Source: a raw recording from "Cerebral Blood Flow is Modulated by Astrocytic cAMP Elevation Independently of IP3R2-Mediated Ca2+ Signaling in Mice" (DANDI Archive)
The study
The authors ask whether raising cAMP in mouse cortical astrocytes changes blood vessel diameter, and whether this needs calcium release through IP3R2. Astrocytes express bPAC, a bacterial enzyme that makes cAMP under blue light, delivered by AAV.

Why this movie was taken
It is one of many recordings comparing IP3R2 wild-type and knockout mice; it was not selected for what it shows. This is a wild-type female, 15 weeks, awake; somatosensory cortex seen from above with a one-photon macroscope. Albumin-mScarlet labels plasma, so surface vessels are bright; neither cAMP nor calcium is imaged. Left: fluorescence. Right: smoothed change from the first 14 s, -5% (black) to +5% (white), mid-grey none. Bright lines along both walls mean widening, dark lines narrowing, one of each movement. Blue light is on at 14.2-15.2 s; its leak into the camera may dim vessels then. The clip runs 0-89.4 s, 150 frames about 0.6 s apart, each averaging three raw frames (255-704 of 1600). Small sideways shifts were corrected and broad brightness changes divided out of both panels, so overall brightness is not informative. Scale unknown; the view may be rotated or mirrored.

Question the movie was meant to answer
Does the diameter of any surface vessel change after the light pulse and, if so, which vessels, in which direction and when?

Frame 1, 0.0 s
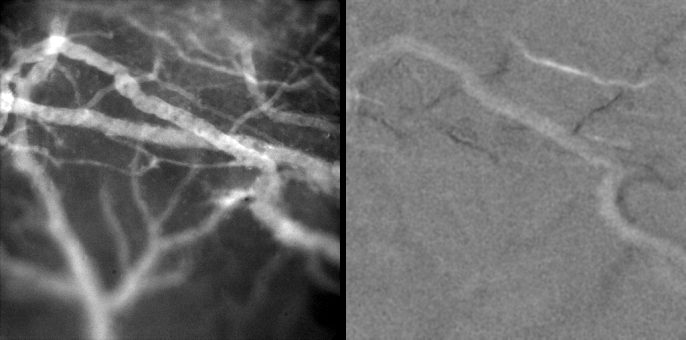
The surface vessels of this awake mouse's cortex are already departing slightly from their resting average, 14 s before any light. Labelled plasma fills a pial network: long, fairly even-calibre trunks that cross one another, probably including arteries, thin branches between them, and a smooth, converging tree that is probably venous. Arterial smooth muscle sets calibre by balancing calcium-driven contraction against relaxing signals. Neurons, endothelium and astrocytes, whose endfeet wrap penetrating vessels and border the pial surface, all influence that tone. The blue pulse will make bPAC raise cAMP inside astrocytes, testing whether this alone shifts tone; this wild-type animal retains IP3R2, the astrocyte's main calcium-release channel.

At this moment the long diagonal trunk and its curved continuation are mildly bright across the whole lumen rather than along paired walls, which could mean more plasma in the light path or slight fullness. The curve is dark along its inner edge only, favouring a small sideways shift there. One thin vessel is strongly bright, while several fine branches are dark, so they probably hold less plasma or are narrower than average. The venous-looking tree is near neutral. Such uneven variation fits spontaneous vasomotion or arousal, the background against which any light response must stand out.

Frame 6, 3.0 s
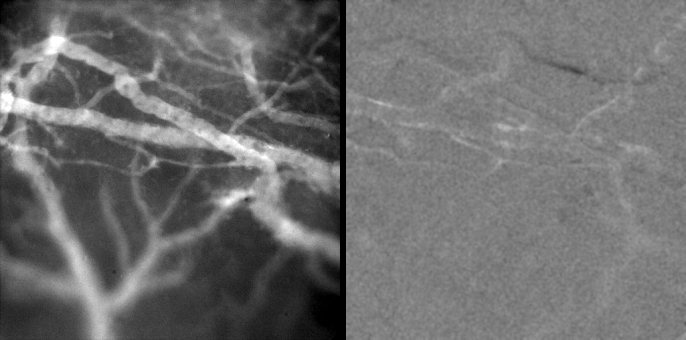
The crossing trunk, the long vessel that runs beneath the diagonal one, is probably dilating slightly with its side branches, 11 s before bPAC is activated. It reaches about 2% above its resting width at 3.0 s, with both walls moving outward along separate stretches, although its bright wall streaks are patchy by eye. The thin branch beside the diagonal trunk, which probably arises from the crossing trunk, fades from dark to neutral by about 1.8 s and is now bright, and neighbouring fine branches follow. One artery and its daughters relaxing together would explain this. The change is small, so a little tissue movement cannot be excluded.

The thin vessel that started bright has done the reverse and is now dark, as it would if red-cell-rich blood were passing through it.

The diagonal trunk loses most of its whole-lumen brightness within 0.6 s and keeps its width, so a passing change in plasma content is likelier there than fullness. It joins the venous-looking tree through a limb that passes under the crossing trunk, so it is probably a vein. The rest of that tree stays neutral.

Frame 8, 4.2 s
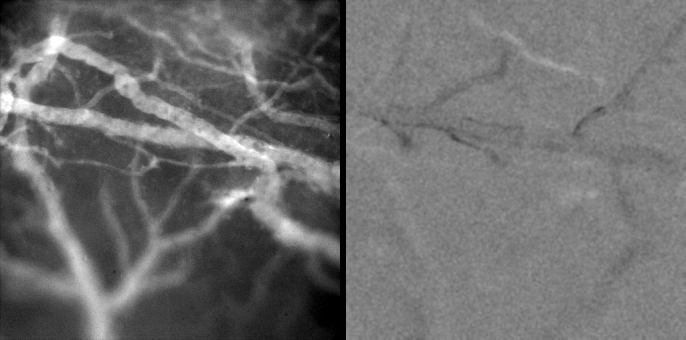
The small arterial dilation has reversed: the crossing trunk returns from about 2% above its resting width at 3.0 s to just below it at 4.2 s, and its side branches turn from bright to dark with it. Such speed is compatible with smooth muscle. In awake mice a pial artery can begin to widen about 0.6 s after locomotion starts [PMC7556878] and peak 1.3-2 s after a brief whisker stimulus [PMC7481125], and cerebral vasomotion spans roughly 0.05-0.25 Hz [PMC12361817]. Spontaneous tone is therefore the likeliest cause, with little tissue displacement in these seconds.

The upper thin vessel swings the opposite way, from dark to bright. It probably exchanges red-cell-rich for plasma-rich blood as arterial inflow changes, though a local focus shift could mimic this.

The inner edge of the curve, where it borders the neighbouring trunk, darkens at 3.6 s and has largely recovered by 4.2 s without a matching outer-wall line, favouring local displacement over constriction. bPAC is still unstimulated, so astrocytic cAMP evoked by light cannot explain any of this. A light response will have to stand out from such spontaneous swings in timing, size or duration.

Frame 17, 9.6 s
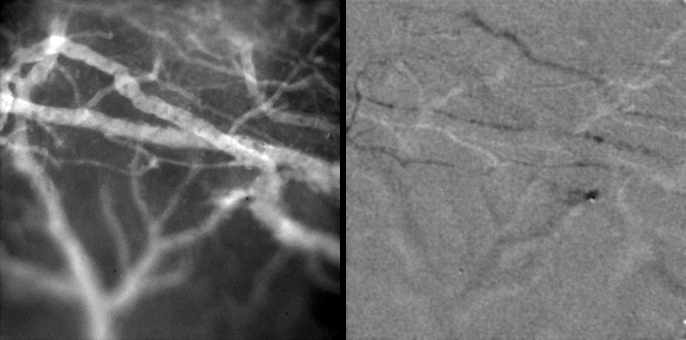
The mouse has probably moved by 9.6 s, displacing the cortex faster than vascular muscle normally acts. Dark upper and bright lower edges appear together on the crossing trunk, as expected when a vessel shifts sideways. Weak bright and dark edges now also mark the previously neutral venous-looking tree. Involvement of both vessel types favours bulk movement over a change in smooth-muscle tone.

Before this, the crossing trunk carried faint dark lines near both walls from 7.2 s, still clearly paired at 9.0 s. Its width was about 1% below rest, which fits a slight spontaneous narrowing between dilations. The curve's inner edge and the trunk wall facing it brightened from 4.8 s, clearest at 7.2 s, without matching outer lines, so small displacement or defocus is likelier than dilation there.

The upper thin vessel flips from bright to slightly dark, bright and dark again. The latest darkening begins along its upstream part before the part nearer its junction, as a passing column of red-cell-rich blood would. bPAC remains unstimulated.

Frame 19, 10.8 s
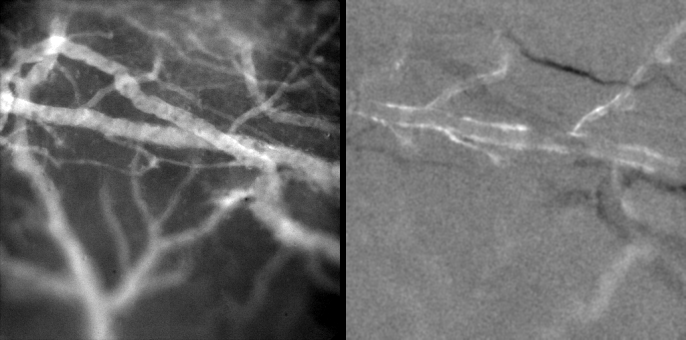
The crossing trunk is widening, more than 3 s before bPAC is activated. At 10.2 s its brightening is mostly along the lower wall; by 10.8 s crisp bright lines flank both walls over a good stretch, and the trunk is about 6% wider than at rest, which sideways shift alone would not produce. The venous-looking tree and the diagonal trunk keep their width, so this is selective and supports the crossing trunk being an artery.

The timing, about a second after the suspected movement, fits arousal or locomotion: pial arteries of awake mice can begin to dilate about 0.6 s after locomotion starts [PMC7556878]. Light-evoked astrocytic cAMP cannot be the cause.

The kinked branch that passes under the diagonal trunk and the thin branch beside that trunk brighten too, so the artery's daughters probably dilate with it. A deeper, blurred vessel below the curve brightens at the same moment and may belong to the same arterial supply. The curve is dark along one edge and bright along the other, so displacement is superimposed. The upper thin vessel is strongly dark, probably with red-cell-rich blood. Whether the trunk's dilation persists will determine the baseline the light pulse meets.

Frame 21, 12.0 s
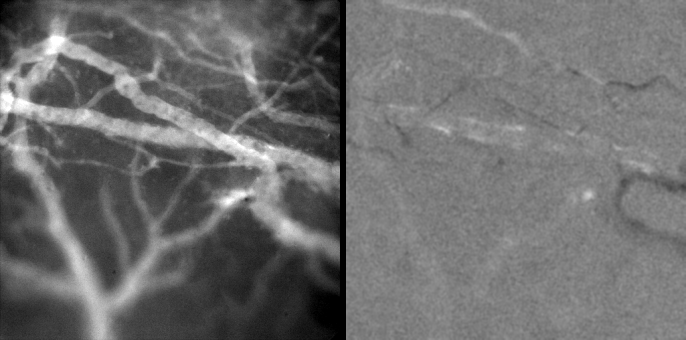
The crossing artery is returning from its dilation but has not yet reached its resting calibre. It is about 7% wider than at rest at 11.4 s, with crisp bright lines along both walls, and about 3-4% wider at 12.0 s, when fainter, broken pairs remain. The thin branch beside the diagonal trunk falls from bright to near neutral or slightly dark in the same step, so the whole arterial tree is probably shrinking together.

A smooth-muscle relaxation lasting about 2 s is brief but plausible: in awake mice a whisker-evoked pial dilation averages 7.5% and peaks within 1.3-2 s [PMC7481125]. A pressure pulse after the movement could add to it. Refocusing is less likely, because the venous-looking tree and the diagonal trunk keep their width throughout and the artery's edges do not blur.

The upper thin vessel loses its darkness from its upstream part, where brightness follows, as plasma-rich blood replacing red-cell-rich blood would. The curve's inner edge and the trunk wall facing it are now dark without matching outer lines, favouring displacement there. A light-evoked response will need to outdo such spontaneous events.

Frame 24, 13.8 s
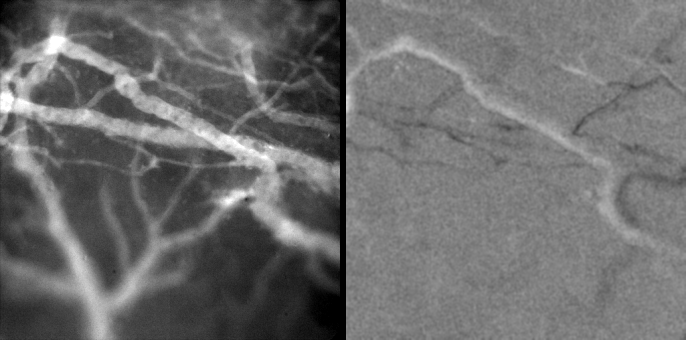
The diagonal trunk and its curved continuation are probably carrying a larger plasma fraction just before bPAC is activated. Whole-lumen brightness is faint at 13.2 s and clear at 13.8 s, running along this connected vessel from the arch where it begins and sparing the trunk it crosses. No paired wall lines accompany it, so dilation is not shown; a brief fall in the density of red cells, which exclude the labelled albumin, would fit. The trunk was slightly darker than average at 10.2-12.0 s, while the crossing artery was wide. A vein draining the surge might first receive more red cells and then, as inflow falls, more plasma, although that link is a guess. The rise begins before the light, so evoked cAMP cannot have started it.

The crossing artery is back near its resting width, with thin, broken dark lines near both walls. Its fine branches darken at the same moment, so the tree has probably narrowed slightly below rest after its dilation. The curve's inner edge stays dark on one side only. The network therefore meets the pulse with arterial tone still fluctuating.

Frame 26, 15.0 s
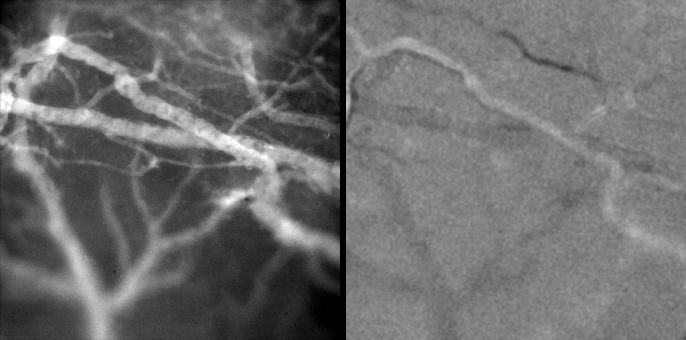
Astrocytic bPAC is now under blue light, so the enzyme should be converting ATP to cAMP, but no vessel shows a convincing diameter response by 15.0 s, about 0.8 s into the pulse. That is unsurprising: cAMP must accumulate and act on astrocytes before any signal reaches smooth muscle.

The crossing artery dims across its lumen and the venous-looking tree follows faintly. Because both vessel types are affected and stray blue light lowers vessel contrast, this is probably light leak rather than constriction. The artery's dark wall lines strengthen at 14.4 s, when it is about 1-2% narrower than at rest, but largely fade by 15.0 s, so this narrowing began before the light and is not sustained.

The thin branch beside the diagonal trunk turns from dark to partly bright despite the leak, which may be the first sign of the arterial tree widening again. The upper thin vessel turns dark, repeating the opposite swing seen around the earlier dilations and probably marking red-cell-rich blood. The diagonal trunk stays bright across its lumen, continuing its pre-pulse rise in plasma.

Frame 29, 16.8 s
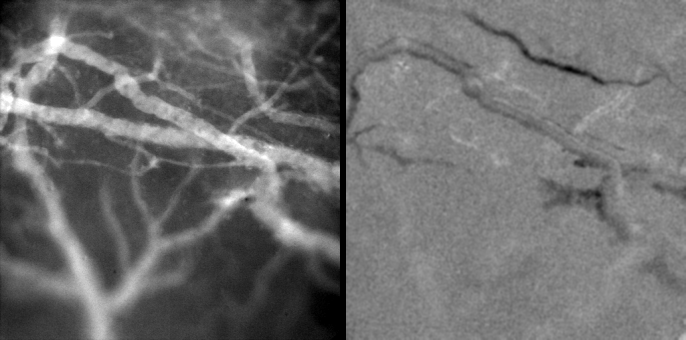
The crossing artery and its branches may be dilating slightly, about 2.5 s after light onset. The thin branch beside the diagonal trunk and the kinked branch are bright, and the trunk widens from about 1-2% below rest at 14.4 s to about 1% above it, most clearly beyond the diagonal trunk. Astrocytic cAMP could relax arterial muscle with this delay, but a startle or arousal response to the flash, or the next spontaneous swing, would look the same: the change at 3.0 s was as large.

The diagonal trunk, probably a vein, loses its plasma signal from 15.6 s and is darker than average by 16.8 s, with dark lines along parts of both walls, while the curve beyond it stays bright until 16.2 s. Plasma-rich blood therefore seems to pass from trunk to curve with red-cell-rich blood behind. Its width changes by only about 1%, so constriction is not shown.

The upper thin vessel darkens steadily along more of its length, probably with red-cell-rich blood. The venous branch tip and adjoining inner edge of the curve darken together, favouring local displacement there. The dimming of the crossing artery and venous tree disappears by 15.6 s, once the light ends, supporting light leak.

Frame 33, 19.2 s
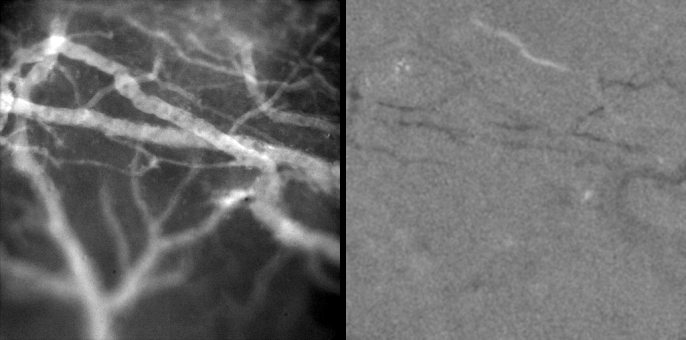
The crossing artery's slight dilation peaks at about 2% near 17.4 s, 3 s after light onset, and has gone by 19.2 s. Its side branches fade with it. Its size and length match the spontaneous swing at 3.0 s, so it cannot be assigned to cAMP, though it is the first widening whose timing would allow it.

Thin dark lines emerge along stretches of both walls from 18.0 s and grow clearer. The upstream stretches narrow to about 1-2% below rest, while the part beyond the diagonal trunk is still slightly wide. Smooth muscle tightening after astrocytic cAMP rises would fit this delay, but similar faint pairs appeared before light, so spontaneous tone or arousal remains possible. The main venous trunk stays near neutral, and the diagonal trunk's darkness fades from 18.0 s as its lumen returns toward its average.

The upper thin vessel regains plasma signal progressively: its dark stretch retreats along its length toward the junction and brightness follows behind. This sequence suggests a red-cell-rich column being replaced by plasma-rich blood, although gradual tilt could mimic it. The curve's edges darken diffusely, so constriction there is uncertain.

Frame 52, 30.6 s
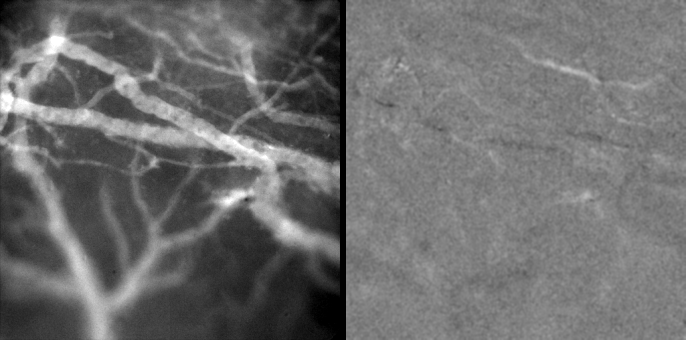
The crossing artery stays near or slightly below its resting calibre for about 12 s, with shallow narrowings rather than one sustained constriction. Paired dark wall lines are clearest at 20.4-21.0 s, about 6-7 s after light onset, and the trunk dips to about 1-2% below rest at 20.4, 24.0-24.6 and 29.4-30.0 s before returning to rest at 30.6 s. These dips are uneven along the trunk and scarcely deeper than the roughly 1.5% dips before light. A weak astrocytic cAMP effect could be hidden in them, but spontaneous tone explains them as well. No new dilation interrupts this stretch.

By 22.8 s the lower wall is much darker than the upper, so a small lasting displacement contributes, and only broken fragments remain at 30.6 s. The venous tree stays near neutral.

The diagonal trunk shows no sustained constriction: at 21.0 s its dark edge has a bright line alongside, as a sideways shift would produce.

The upper thin vessel turns dark, neutral, then bright, and its continuation finally brightens too. Changing red-cell content fits; light-evoked dilation is unlikely because this vessel fluctuated before light.

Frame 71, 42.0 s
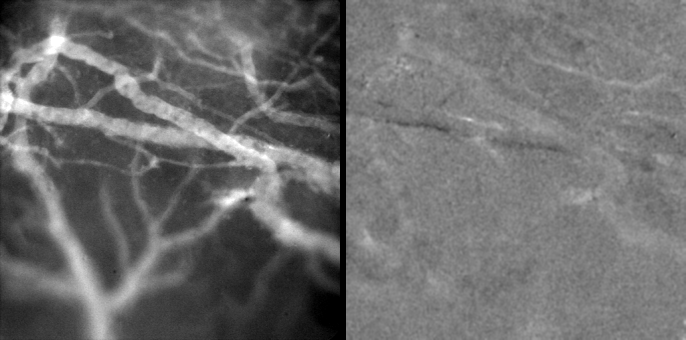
The crossing artery dilates twice more, briefly, and narrows again by 40.8 s. It reaches about 3% above rest at 31.8 s, with bright lines along parts of both walls and its side branches bright, then about 2% at 37.8 s. Between and after these it sits up to 2% below rest. Its lower wall is often the darker one and its upper wall partly bright at 40.2-42.0 s, so a small sideways displacement is superimposed. The venous tree keeps its width. These swings are the size of that at 3.0 s and come 17 s or more after light, so spontaneous vasomotion or arousal is likelier than evoked cAMP. No sustained response is evident.

The diagonal trunk and curve brighten across the lumen at 35.4-36.0 s and again at 40.8-42.0 s, each about 3-4 s after an arterial dilation, without widening. Plasma-rich blood probably returns through this vein as the surge passes.

In the upper thin vessel, plasma signal brightens upstream, then to the junction, then beyond, reaching the daughter branches unequally. Uneven red-cell partitioning fits. Darkness along the thin arterial branch at 40.2 s probably reflects narrowing with its parent.

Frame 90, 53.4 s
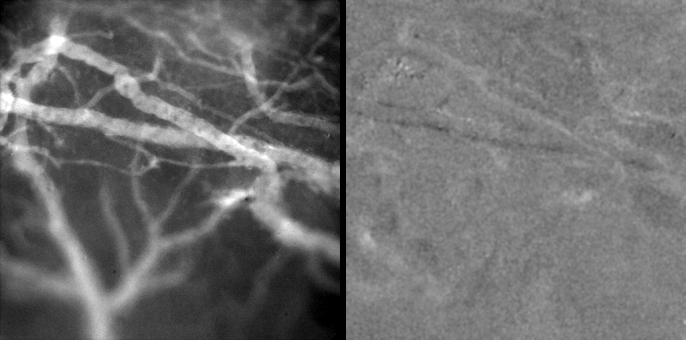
The crossing artery has one further brief dilation, about 3% at 49.2 s, 35 s after light onset, and otherwise stays close to or slightly below rest. At 49.2 s bright lines mark stretches of both walls, and the thin and kinked branches brighten with them; by 52-53 s the trunk is 1-2% narrower than at rest. Its lower wall is dark at 43.8-45.6 s and again, as a thinner line, at 53.4 s, with bright streaks on the upper wall, so lasting displacement exaggerates the narrowing. The venous tree does not widen. Repeated swings of this size preceded bPAC activation, so spontaneous tone or arousal is likelier than evoked cAMP.

The upper thin vessel turns strongly dark at 48.0 s, just before the dilation, is bright along its length by 49.8-51.6 s and is near neutral by 53.4 s. Red-cell-rich and then plasma-rich blood probably passes through it as arterial inflow changes.

The diagonal trunk and curve brighten across the lumen at 51.6-52.2 s, about 2-3 s after the dilation, then mostly fade. A weaker rise at 46.8 s in the trunk reaches the curve at 48.0 s, consistent with plasma-rich blood moving from trunk to curve.

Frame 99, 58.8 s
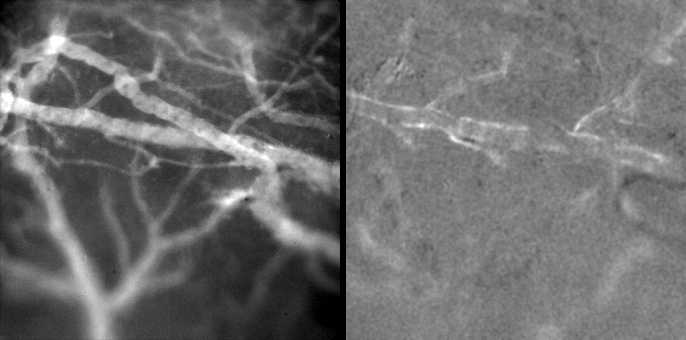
The crossing trunk and its side branches are dilating together, in a burst that begins between 57.6 and 58.8 s, over 43 s after light onset. The trunk goes from its resting width to about 5% above it, and crisp bright lines replace its dark lower-wall line and now flank both walls. The kinked branch that passes under the diagonal trunk brightens with it, as does the thin branch beside that trunk. The diagonal trunk and main venous trunk show no paired lines and keep their width, supporting one relaxing arterial tree. The same vessels changed together at 10.8 s, before light. This precedent and the late timing favour arousal or movement over evoked cAMP. The curve's one-sided dark edge suggests some tissue movement; the deeper vessel below the curve brightens too, as it did at 10.8 s, and may belong to the same arterial supply.

Earlier, plasma-rich blood passes along the upper thin vessel: brightness builds by 56.4 s, remains only farther along at 57.0 s, then reaches the next segment by 57.6 s with darkness behind. This favours flow over refocusing.

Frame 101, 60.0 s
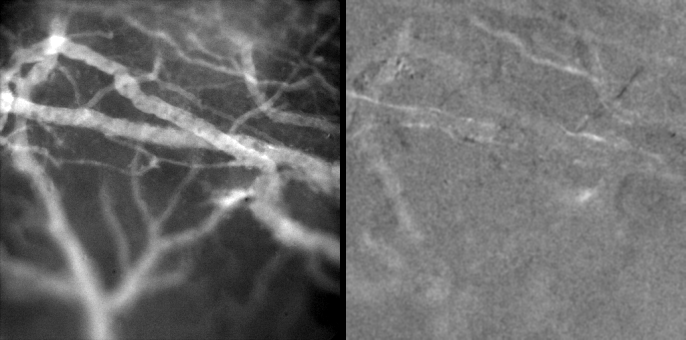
The crossing artery's dilation peaks at about 5% at 58.8-59.4 s and has half faded by 60.0 s. Bright lines still flank both walls at 59.4 s; by 60.0 s a faint broken pair, part of the upper wall and a short stretch beyond the diagonal trunk remain, and the trunk is about 3% wider than at rest. The kinked branch loses its brightness too; the thin branch fades near its origin and turns dark farther out, as narrowing or red-cell-rich blood would make it. The event is brief, about 2 s, like that at 10.2-12.0 s. Active smooth-muscle relaxation and re-tightening can be this quick in awake pial arteries, although a short rise in arterial pressure stretching the wall would look the same. A change in focus is less likely, because the veins keep their width and the artery's edges do not blur.

Plasma signal advances along the upper thin vessel, from one portion at 59.4 s to its junction by 60.0 s, again favouring flow. The venous tip beside the curve brightens across its lumen without paired walls, so venous dilation is not shown.

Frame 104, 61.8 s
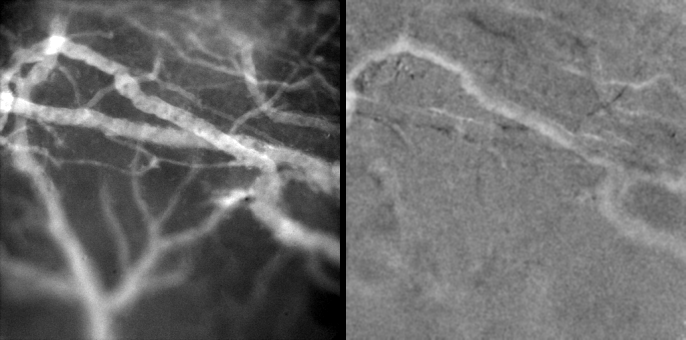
A plasma-rich stretch of blood is probably filling the diagonal trunk and its curve, about 2.4 s after the crossing artery's dilation peaked. Plasma signal rises faintly near the trunk's first bend by 61.2 s, then strongly and almost without a break through the curve by 61.8 s. It is as strong as the filling seen before light, which likewise followed an arterial dilation, by about 3 s. It fills the lumen without paired wall lines and spares the crossing trunk, so lower red-cell density fits better than dilation or bulk movement. The diagonal trunk is probably a vein, so its plasma fraction may swing as the arterial surge drains. The early start in the arch and trunk suggests flow toward the curve, though each step is close to the sampling interval.

In the upper thin vessel, the bright stretch clears from upstream by 61.2 s and reaches branches beyond the junction by 61.8 s, with darkness behind, again supporting flow.

The crossing artery is back near its resting width, with a bright upper wall and dark lower-wall fragments that suggest slight displacement. The thin branch's darkness spreads, then recedes. Nothing here indicates an effect of evoked cAMP.

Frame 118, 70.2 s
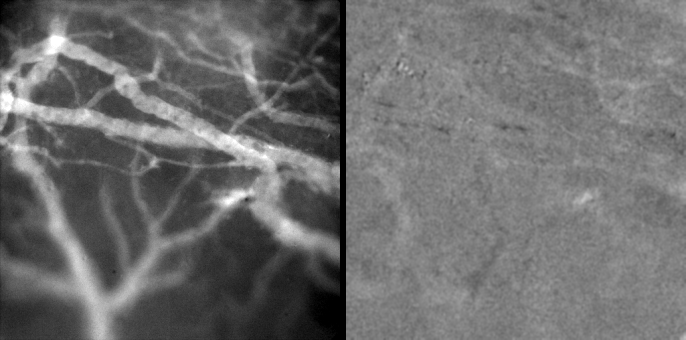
The diagonal trunk's plasma-rich stretch washes out, and the cortex ends this interval near its resting average, 56 s after light onset. Lumen brightness is much reduced by 63.0 s, returns weakly in trunk and curve at 67.2 s, and is almost gone by 70.2 s. Passing changes in red-cell density still fit best.

The crossing trunk may narrow slightly and briefly: broken dark lines border parts of both walls at 67.2-69.0 s, then leave only fragments by 70.2 s. As similar faint pairs preceded bPAC activation, spontaneous arterial tone or movement is likelier than a late cAMP effect.

The thin branch from the crossing trunk is dark along most of its length at 64.8 s and recovers by 70.2 s, consistent with red-cell-rich blood or narrowing. The venous tip beside the curve brightens from 64.8 s, dips at 67.2 s just as the curve brightens, then peaks. Those opposite swings suggest a local focus shift, though changing plasma inflow is possible; the rest of the venous tree shows no widening.

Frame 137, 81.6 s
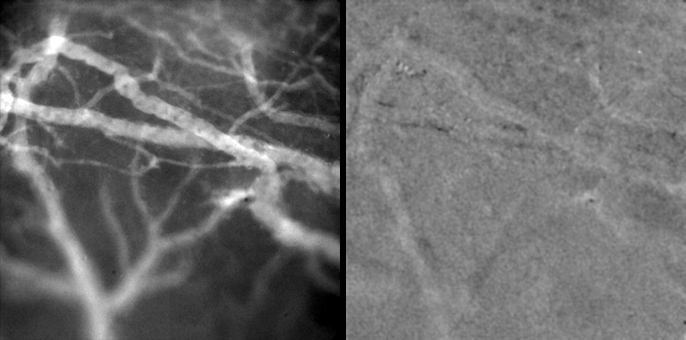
The crossing artery dilates again at 70.8-73.8 s, about 57 s after light onset, reaching about 4% above rest at 71.4 and 73.2 s. The stretch beyond the diagonal trunk widens most, up to about 6%, and shows bright paired lines at 72.0 s; elsewhere the upper wall is the brighter, because the lower wall carries the displacement that has kept it dark. The kinked and thin branches brighten too, while the main venous trunk brightens faintly without widening. The cortex shifts slightly at 71-73 s and the venous tip darkens, so the mouse probably moved, and arousal or locomotion could drive the dilation. Similar pairing of movement and dilation before light argues against evoked cAMP. Broken dark wall lines return from 78.0 s, with the trunk at or just below rest.

The diagonal trunk fills with plasma-rich blood about 2-3 s after the dilation: it is faintly bright at 73.8 s while the curve's inner edge is still dark, its signal runs unbroken through both by 75.6 s, and it mostly fades by 78.0 s. The curve peaks slightly after the trunk, supporting flow that way.

Red-cell-rich blood probably darkens the upper thin vessel at 72.0 s. Its far stretch and junction are bright at 75.6 s, and a new bright stretch enters upstream at 79.8 s.

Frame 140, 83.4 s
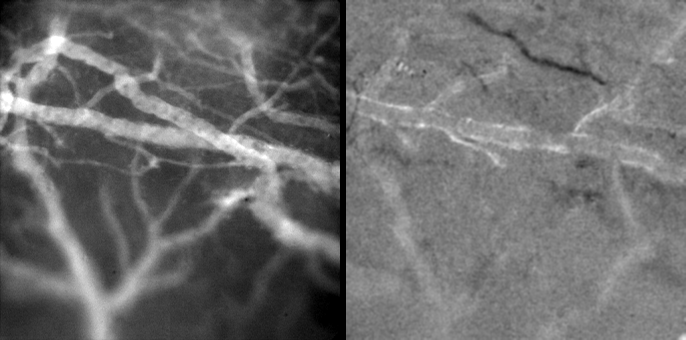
The crossing trunk and its branches are dilating together again, about 69 s after light onset. The thin branch brightens faintly from 82.2 s and a lower side branch from 82.8 s; by 83.4 s crisp bright lines flank much of the trunk on both walls, it is about 5% wider than at rest, and the kinked branch brightens too. The diagonal and main venous trunks show no paired lines and keep their width, so one arterial tree is distending. Arousal or locomotion could relax its muscle or raise arterial pressure. The resemblance to 10.8 s, before bPAC activation, and to the repeated smaller episodes since argues against a specific cAMP effect.

The upper thin vessel begins darkening at 82.8 s and is strongly dark along most of its length by 83.4 s. It also darkened around the 10.8, 49.2, 58.8 and 72 s dilations, so red-cell-rich blood probably surges through it as arterial inflow rises, although narrowing or a shared focus shift could explain it. The deeper vessel below the curve brightens with the arterial tree, as before. Dark patches at the venous tip keep tissue movement possible. The diagonal trunk's faint lumen brightness, still present at 82.2 s, is gone.

